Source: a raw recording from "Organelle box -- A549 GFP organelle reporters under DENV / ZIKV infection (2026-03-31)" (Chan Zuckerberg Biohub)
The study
Live A549 human lung adenocarcinoma cells, each well carrying one of six GFP-tagged organelle markers, were imaged in 3D every 6 h on a spinning-disk confocal, in two uninfected wells, one Dengue-infected well and one Zika-infected well per marker. Filming began a few hours after virus was added to the infected wells; no dose is given.

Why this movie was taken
It is one uninfected control field (well A5) of a systematic collection for comparing organelles with and without infection; it was not chosen for any event. Left panel: GFP-tagged CLTA, a marker for clathrin-coated vesicles, as a maximum projection that may not span the cells' whole depth, gamma 0.7, with the brightest parts possibly saturated. Right panel: label-free phase of the same field, one plane, reconstructed from brightfield. 0.352 µm per pixel. Only 4 frames, at 0, 6, 12 and 18 h after the first; cells can move, divide or detach unseen between them. Contrast is fixed; bleaching, drift and focus are not corrected. No nuclear, membrane or infection channel is shown. Fields of one well may overlap.

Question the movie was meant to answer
Without virus, how are the CLTA signal and the cells' number, shape and arrangement at each time point, and do they change over 18 h?

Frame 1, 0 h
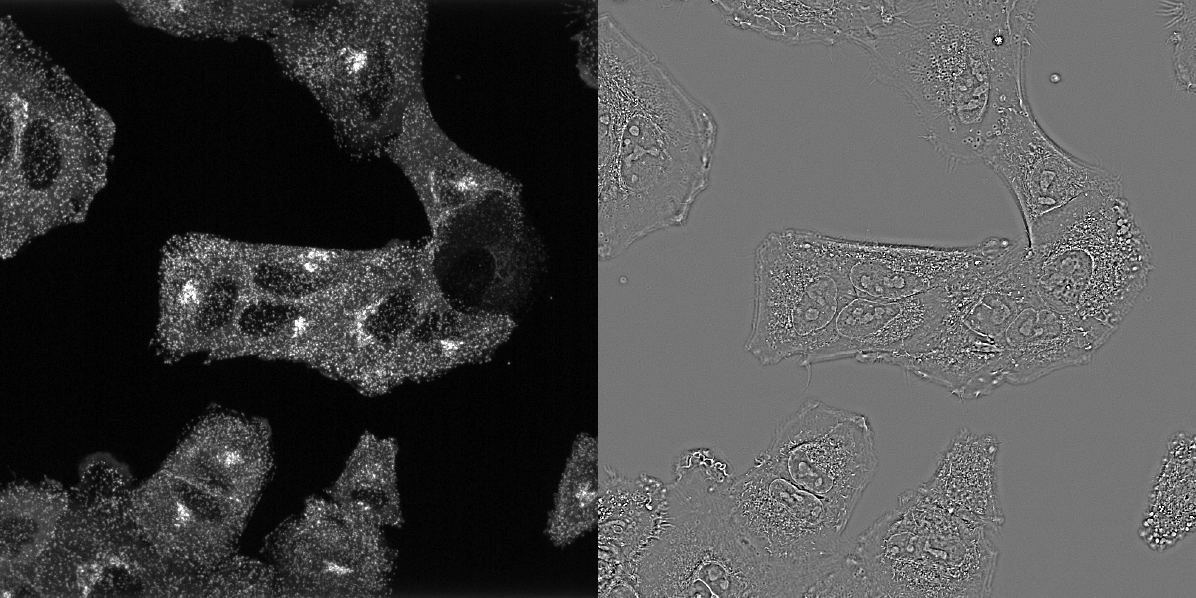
These A549 lung epithelial cells are running routine clathrin traffic, with no virus present. Clathrin light chain A (CLTA) binds the heavy chains of the three-legged triskelia that assemble into coats. At the plasma membrane the coats bud vesicles carrying receptors and nutrients inward; at the trans-Golgi network and endosomes they sort cargo such as lysosomal enzymes. Coats form and disassemble within about a minute or two, so 6 h sampling reports the steady-state distribution rather than single budding events. Dengue and Zika commonly enter cells by clathrin-mediated endocytosis and later remodel internal membranes, so this well sets the baseline.

Both pools are visible now. CLTA puncta cover most cells out to their margins, and many cells have one bright cluster beside the nucleus, probably trans-Golgi and nearby endosomes. A fainter haze fits unassembled cytosolic clathrin and is weaker over nuclei; the puncta there probably sit on membrane above or below, merged by the projection. One cell at the bend of the central island is very dim, yet phase shows it spread with an intact nucleus, so it probably expresses little tagged CLTA. The cells form flat, subconfluent islands with free edges and wide gaps, leaving room to spread, migrate or divide, and no obvious mitotic rounding is visible.

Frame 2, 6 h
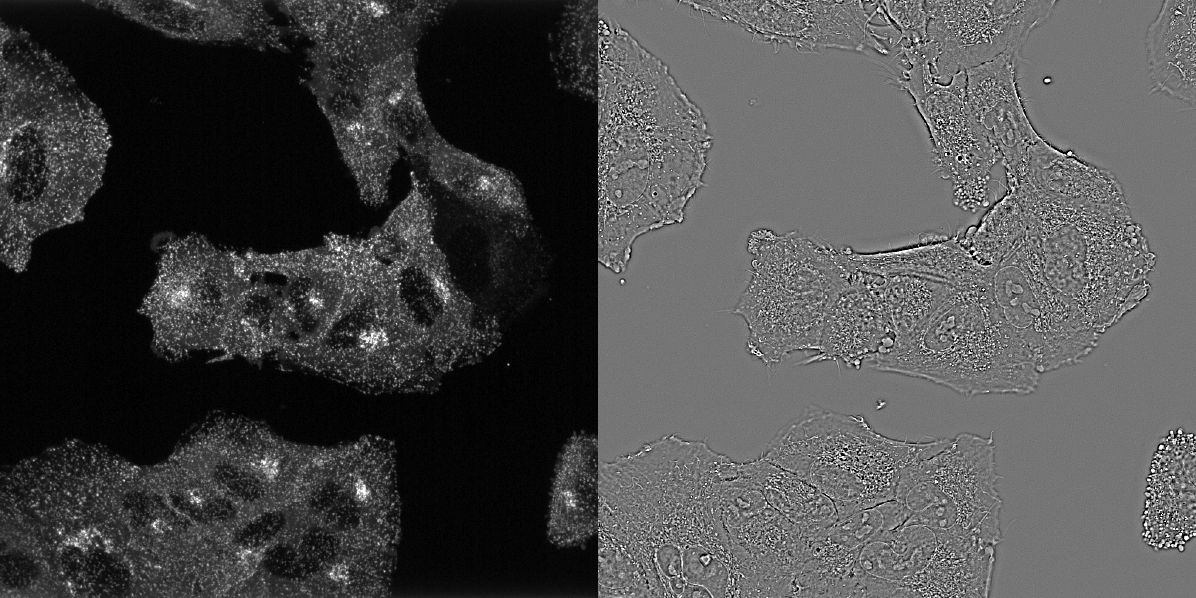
Over these 6 h the cells change shape and close gaps while their clathrin organisation holds. The two lower islands already touched at their base; now cells have spread into the cleft between them and made one continuous sheet, probably by actin-driven protrusion, though division or arrivals from outside the field may have added cells, since a few more nuclei are visible there. Above, a cell with a tapered end now projects into open space beside the bridge of cells, and a slit has opened next to it, which suggests migration or partial retraction. The central island still has about five nuclei besides the dim cell's. Its two middle nuclei, which lay one above the other, now sit side by side in compact, granular cells with blebbed margins, so these cells have probably contracted and thickened; a division is not evident.

CLTA puncta still fill the cells, and juxtanuclear clusters persist in many, as expected if coats keep turning over at a steady balance. Small CLTA-free holes, darker than nuclei and almost as dark as bare substrate, border these compact cells; they could be gaps left as the cells drew apart, or vacuoles. The dim cell remains dim and well spread, supporting low tagged-CLTA expression rather than damage.

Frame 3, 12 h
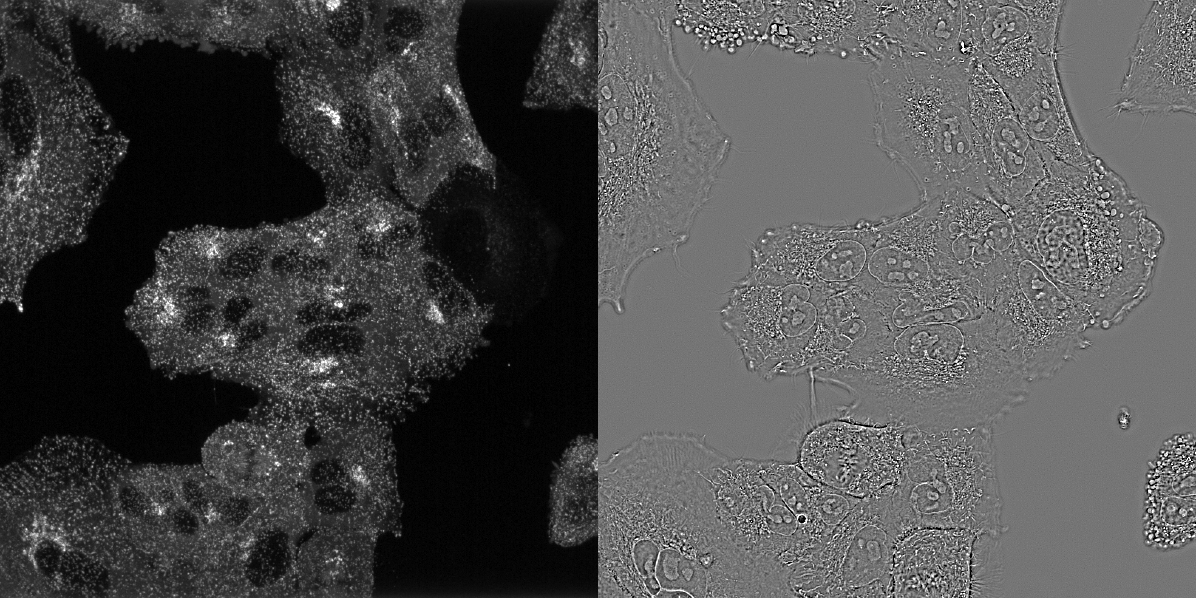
The population is growing and closing its gaps, and two cells are probably in mitosis. At the upper edge of the lower sheet, a cell has rounded up with a sharp phase outline and no nuclear boundary; phase shows a bar of small dense bodies across its middle, as expected of chromosomes aligned on a metaphase plate. CLTA is low along this bar, while haze fills the organelle-poor zones on both sides and is brightest on one, about 40% above cytoplasm farther out. This fits nuclear envelope breakdown, Golgi dispersal (it has no compact juxtanuclear cluster) and perhaps clathrin on the spindle, where in other work it stabilises kinetochore fibres (PMC3567983). A second cell, at the bottom of the sheet, has drawn in from the free edge, leaving thin fibres behind; it also lacks a nuclear outline and a CLTA-dark nucleus and holds a cluster of dense bodies, so it is probably mitotic too.

The central island now has about eight nuclei besides the dim cell's, up from five, so divisions probably occurred unseen, although some cells may have migrated in. Its cells have spread down to meet the lower sheet, leaving a small gap at the new contact; the tapered cell's region has spread and rejoined the island, and the left-hand cell now touches the upper group. The earlier CLTA-free holes are gone, so they were transient. Puncta and clusters persist in interphase cells, so coat traffic seems steady despite this growth.

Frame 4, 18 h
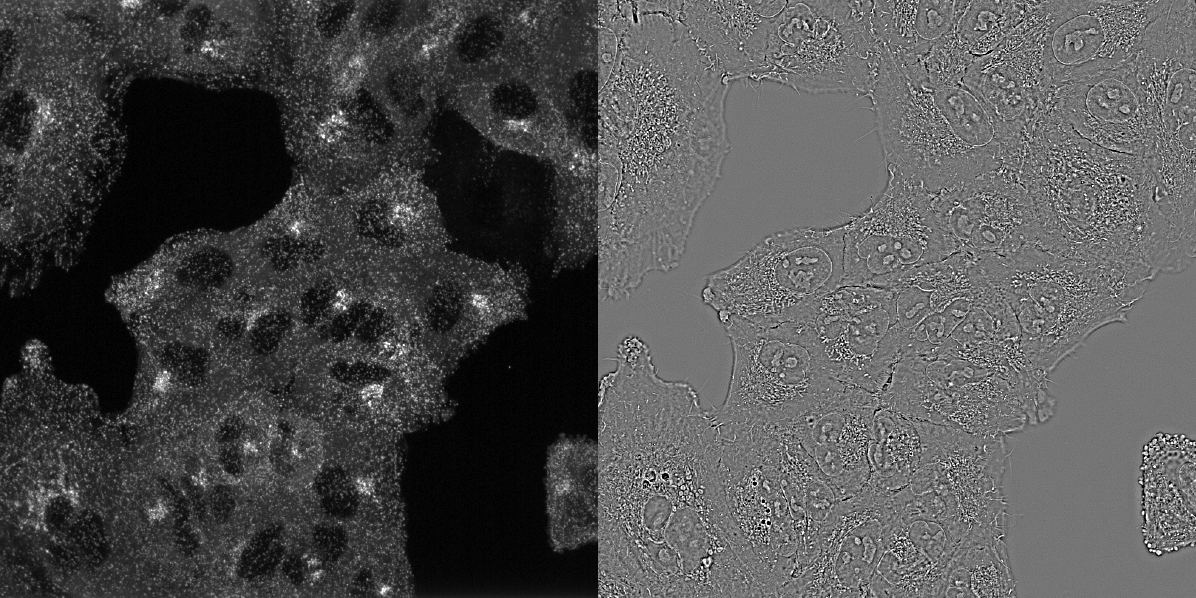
The first probable mitosis appears to have finished: where the rounded cell sat, two small, adjacent cells now have CLTA-dark nuclei and compact juxtanuclear clusters, as expected if nuclear envelopes and Golgi have re-formed. The second has probably finished too, since its place now holds flat cells with several CLTA-dark nuclei, some small, and compact clusters, although which of them are its daughters cannot be told.

The central island and lower sheet have fused broadly. The left-hand cell and the upper group now share a wider contact, and cells have filled the space beyond the dim cell, probably by migration, spreading and division. Cells cover about three quarters of the field, up from a little under half at 0 h, and visible nuclei have gone from about 20 to about 37. A lower-left cell pushes a punctate lobe into the remaining gap. The dim cell stays dim and is now enclosed by brighter neighbours; the isolated cell remains unattached.

Puncta and clusters persist, but individual puncta have dimmed gradually, by about a quarter since 0 h, while the haze between them has barely changed. The puncta stay equally sharp, so defocus is unlikely. Bleaching may contribute, but alone it should dim the haze as well, unless crowding or new synthesis refills it; coats carrying less tagged clathrin are another possibility. Over 18 h, this uninfected population becomes denser without an obvious rearrangement of clathrin.

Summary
These A549 cells keep clathrin coats assembling and disassembling on the plasma membrane, trans-Golgi and endosomes while they spread, migrate and divide. Coats last far less than 6 h, so the persistent puncta and juxtanuclear CLTA clusters report a maintained distribution, not lasting structures. At 0 h the cells form islands with wide gaps. By 6 h the lower cells have closed the cleft between them, and two cells of the central island have become compact. By 12 h the island has about eight nuclei besides the dim cell's, up from five, and touches the lower sheet. One rounded cell there has a bar of probable chromosomes, no nuclear outline and no compact CLTA cluster, which fits metaphase; a second cell at the bottom of the sheet is probably mitotic too. By 18 h two adjacent cells with dark nuclei and compact clusters occupy the first cell's place, so it has probably divided. The islands have fused broadly, leaving smaller gaps. Puncta and clusters persist in interphase cells, but puncta dim gradually.

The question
The movie answers this largely for one field. All four frames show CLTA as dispersed puncta, juxtanuclear clusters in many cells and a cytosolic haze, with no obvious lasting rearrangement. The exceptions are the two probable mitotic cells at 12 h and one persistently dim cell. Puncta contrast falls about 25% over 18 h while the haze between puncta barely changes. Two other uninfected fields, one in another well, show similar puncta dimming, so it should not be read as an infection effect. Cell number and arrangement do change: cells cover about 45, 49, 59 and 74% of the field at successive times, visible nuclei rise from about 20 to about 37 by eye, and islands become fused sheets. Most cells stay flat. Division and arrival from outside cannot be separated at 6 h sampling. Coat dynamics remain untested.

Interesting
1. The metaphase-like cell at 12 h has CLTA haze on both sides of its chromosome bar, brighter on one side than in the surrounding cytoplasm by about 40%. Exclusion by chromosomes explains the dark band but not this excess, so spindle-associated clathrin is plausible, although organelle-free cytosol could also look brighter. Confidence is high for mitosis and moderate for spindle binding. DNA and tubulin labels with imaging every few minutes would separate these.

2. The dim cell stays spread throughout and has a large nucleus with many rounded internal bodies, clearest at 12 h. Its haze is dim as well as its puncta, and other uninfected fields also contain dim cells, so low tagged-CLTA expression is more likely than coats lying outside the projection. It may also be polyploid. Confidence is moderate for low expression and low for ploidy. DNA content and antibody staining for total clathrin would test this.

3. The lower sheet keeps a nearly straight right edge from 0 to 18 h, apart from an inward step at 12 h where the second probable mitotic cell drew in, and the isolated cell across the gap barely moves, while other edges advance. A poorly adhesive patch or scratch, or edge tension, might hold them. Confidence is low; imaging the substrate, and actin and focal adhesions, would help.

